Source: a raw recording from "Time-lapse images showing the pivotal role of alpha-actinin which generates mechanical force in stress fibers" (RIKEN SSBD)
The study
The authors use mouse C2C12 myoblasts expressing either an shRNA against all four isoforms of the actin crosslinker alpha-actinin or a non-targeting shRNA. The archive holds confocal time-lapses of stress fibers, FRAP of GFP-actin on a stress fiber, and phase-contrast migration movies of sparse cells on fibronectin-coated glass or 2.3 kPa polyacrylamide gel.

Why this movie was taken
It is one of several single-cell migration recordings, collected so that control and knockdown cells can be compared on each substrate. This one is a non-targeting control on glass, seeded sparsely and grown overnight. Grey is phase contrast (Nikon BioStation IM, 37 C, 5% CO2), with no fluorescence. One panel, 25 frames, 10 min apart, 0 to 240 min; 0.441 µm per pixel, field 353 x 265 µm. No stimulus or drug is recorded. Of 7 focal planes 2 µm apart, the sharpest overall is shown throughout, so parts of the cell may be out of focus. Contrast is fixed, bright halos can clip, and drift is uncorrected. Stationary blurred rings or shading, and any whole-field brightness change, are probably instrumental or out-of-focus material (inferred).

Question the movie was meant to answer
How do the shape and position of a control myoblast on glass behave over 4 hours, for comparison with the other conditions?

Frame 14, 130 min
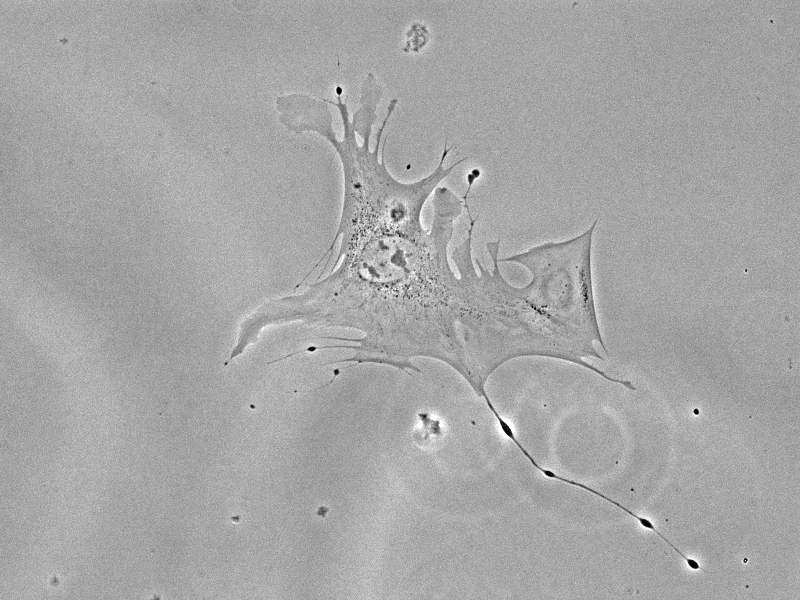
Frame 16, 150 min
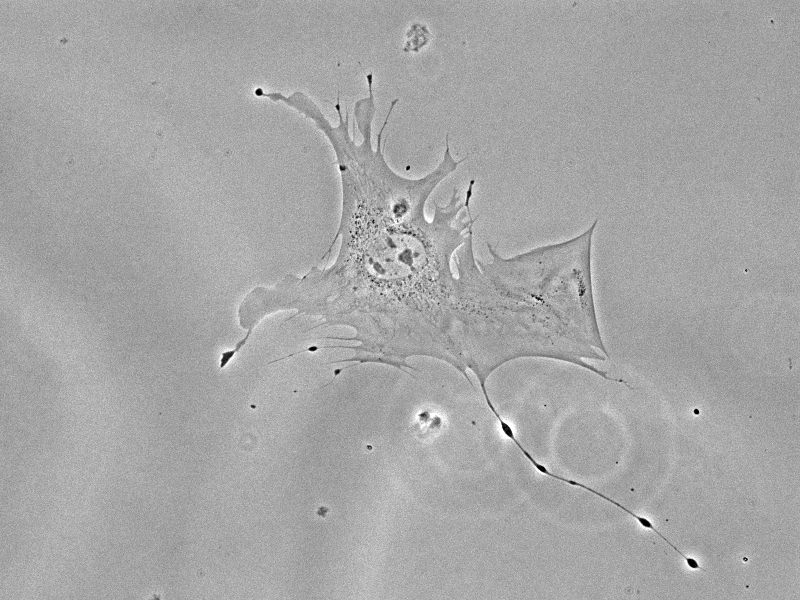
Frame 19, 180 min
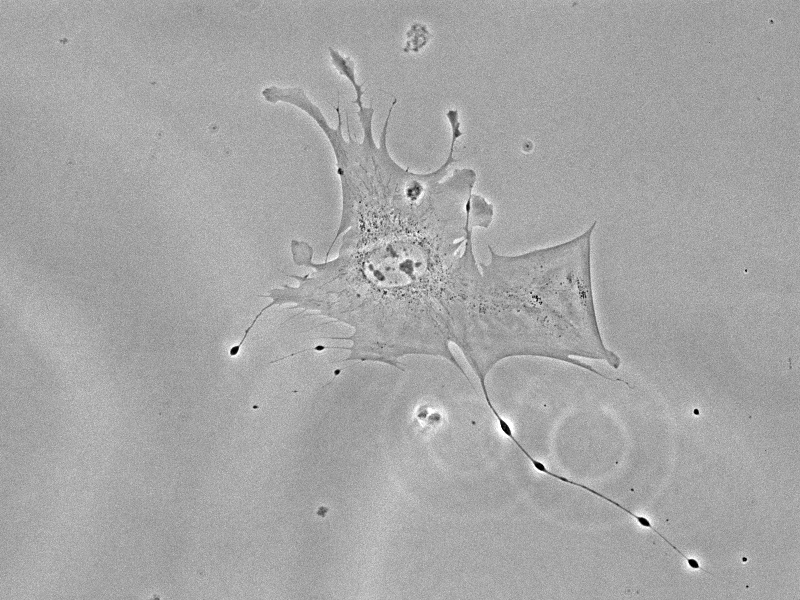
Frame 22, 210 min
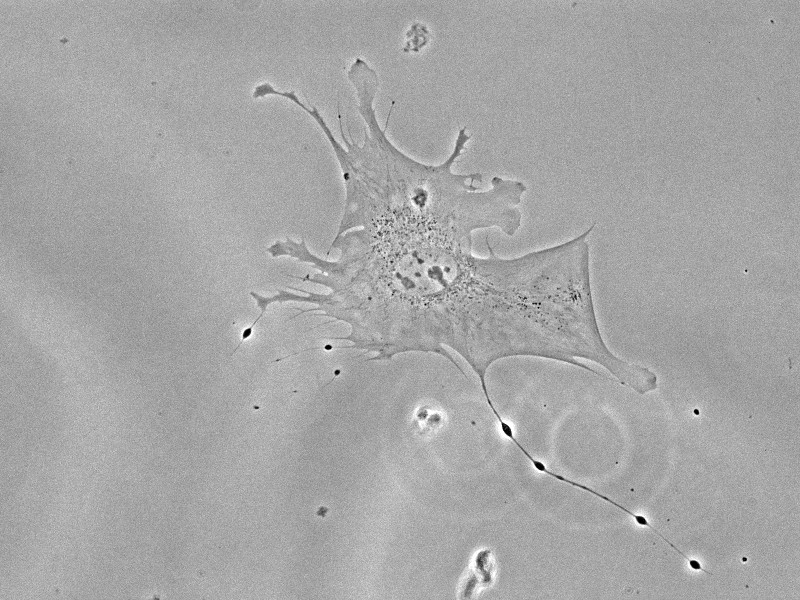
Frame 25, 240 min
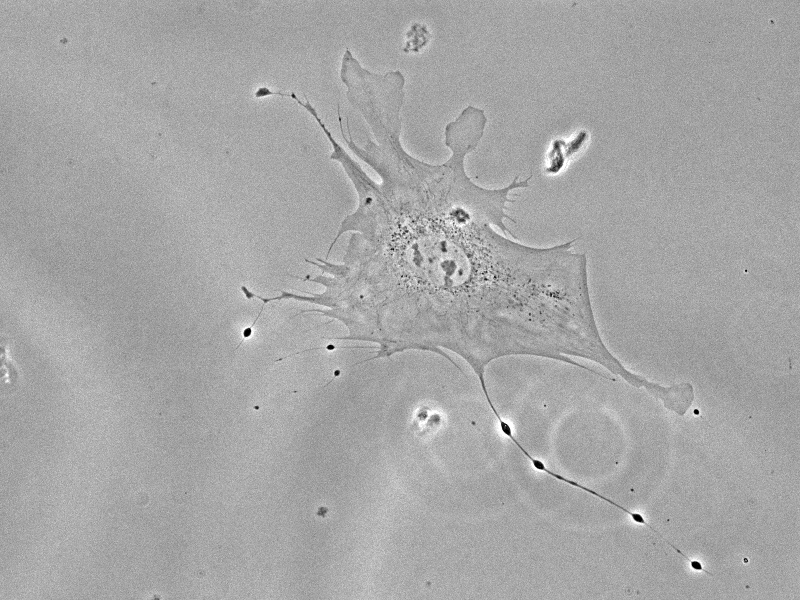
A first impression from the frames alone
A straight bright, granule-free band appears just before the nucleus departs. A narrow band roughly 40-50 µm long crosses the cell beside the nucleus, strongest at 180-190 min and nearly gone by 210 min. Granules stop sharply at it, so it excludes organelles instead of merely brightening them. It connects the region of two concave margins, where tension cables are expected. It could be a transient actin bundle pushing or squeezing the nucleus, a groove in the cell, or a fold (inference).

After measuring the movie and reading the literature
Brief bright band beside a moving nucleus
In one of six recordings, a thin and nearly straight bright line crossed a crawling muscle-precursor cell beside its nucleus for about 10-20 minutes while the nucleus began to slide along it, but one phase-contrast event cannot show what the line was or whether it moved the nucleus.

What cannot be tested comes first. Actin was not imaged, one focal plane of seven is available, and frames are 10 min apart. The band's identity and any force on the nucleus are therefore untested, and the count is one event in one cell.

The band itself is real. At 180 and 190 min a bright line crosses a control myoblast beside its nucleus. None of 245 random lines traced around the nucleus matched its contrast (30.6 and 29.4 against a maximum of 21.1). It is 2.6 µm wide, roughly 45-55 µm long inside the cell, and straight to within about a micron. At 170 min only its left part is visible, and at 200 min it is broken; beside the nucleus both frames fall within the random range. Drift, clipping and lamp changes do not explain it, and sharpness is equally low in later band-free frames. Because the sharpest of seven planes was chosen at each time, a contribution from plane selection cannot be excluded.

Granule exclusion is not supported. An offset profile suggested depletion at 180 min, but 79 and 94 of 245 random lines were as poor in granules as the band, and the site was poorer still in two later frames without it. The sharp lower edge of the granules is partly the nucleus.

The timing is mixed. Fast sliding of the nucleus starts at 180-190 min, with the band already complete, which agrees with the first reader to within one frame. A small retreat from the line had begun at 160-170 min, little above earlier jitter. The retreat is smallest when the band is strongest, and the motion is mainly parallel to it: 10.9 µm along against 5.7 µm away. This counts against a sideways push, though not against guidance.

The band runs from the floor of one concave margin toward the opposite notch, and is brighter than the lamella but dimmer than true gaps. I lean to a transient groove or thinned strip, perhaps along a taut cable (inferred, about 45%), with a halo left by the withdrawing nucleus next (about 25%).

It did not repeat in 0 of 5 other movies, three control and two knockdown, with about ten cells viewed closely in nearly every frame. That judgement is by eye, since the automatic search was confounded by edge halos.

The primary paper was not found. The nearest result opened, PMC7877910, shows transient stress fibres assembling under nuclei of migrating cells by fluorescence; PMC9120458 and PMC8043254 show cables moving nuclei. What remains new is at most one phase-bright strip of unknown identity.

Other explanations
1. Optical effect of nuclear withdrawal (halo or shade-off where nucleus and granules part), about 25%. For: it forms on ground the nucleus was leaving and granule exclusion is not special. Against: it extends well past the nucleus toward the left bay and is separate from the nuclear outline at frame 20. 
2. An actin bundle pushing or squeezing the nucleus, about 10%. For: fast nuclear motion begins with the band complete, and there is some retreat from the line (4.8 and 7.3 px steps) as it fades. Against: the perpendicular step is smallest (0.8 px) between the two frames of strongest band, and motion is mostly parallel to it. A bundle guiding the sliding is not excluded. 
3. Membrane fold or out-of-focus ridge on the upper surface, about 12%. For: bright core with slightly dark flanks. Untestable in one plane. 
4. Foreign thread, focal-plane selection or compression, about 8%. Against: stays in nearly one place, ends within the cell, and sharpness is equally low in band-free frames 23 and 25. Not excluded: the movie shows one plane of seven, chosen by sharpness.

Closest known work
Nearest opened: PMC7877910 (passages): stress fibres form de novo in the ventral cortex, about 80% beneath the nucleus, in migrating U2OS cells. Same: transient straight structures by a moving nucleus. Differs: actin and myosin identified by fluorescence, thin fibres, no phase-bright strip. Left as new at most: one phase-bright, 2.6 µm wide strip between concave margins in a C2C12 cell, identity unknown. 
PMC9120458 (opened, passages): dorsal actin cables move fibroblast nuclei while ventral fibres stay immobile. Same: a cable-nucleus relation. Differs: stained cables attached to nuclei at a wound edge. 
PMC8043254 (opened, passages): dorsal cables and TAN lines; same differences. 
PMC11347286 (opened, passages): review of crosslinkers, stress fibres and nucleus. 
PMC5730574, PMC4714978 (search abstracts only, not opened): actin cap shaping nuclei; arcs fusing into ventral stress fibres.

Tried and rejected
Drift, saturation and background change rejected. Focus change not sufficient, but not excluded. 'Granule-free' not supported against random lines. My own earlier statement that the nucleus had clearly departed before the band was too strong: averaged over three nucleoli the early retreat (4.1 px) only modestly exceeds earlier jitter. Both line detectors ranked frame 20 highest in the main movie but were swamped by edge halos elsewhere. A search for phase-contrast nuclear furrows in C2C12 returned nothing relevant.

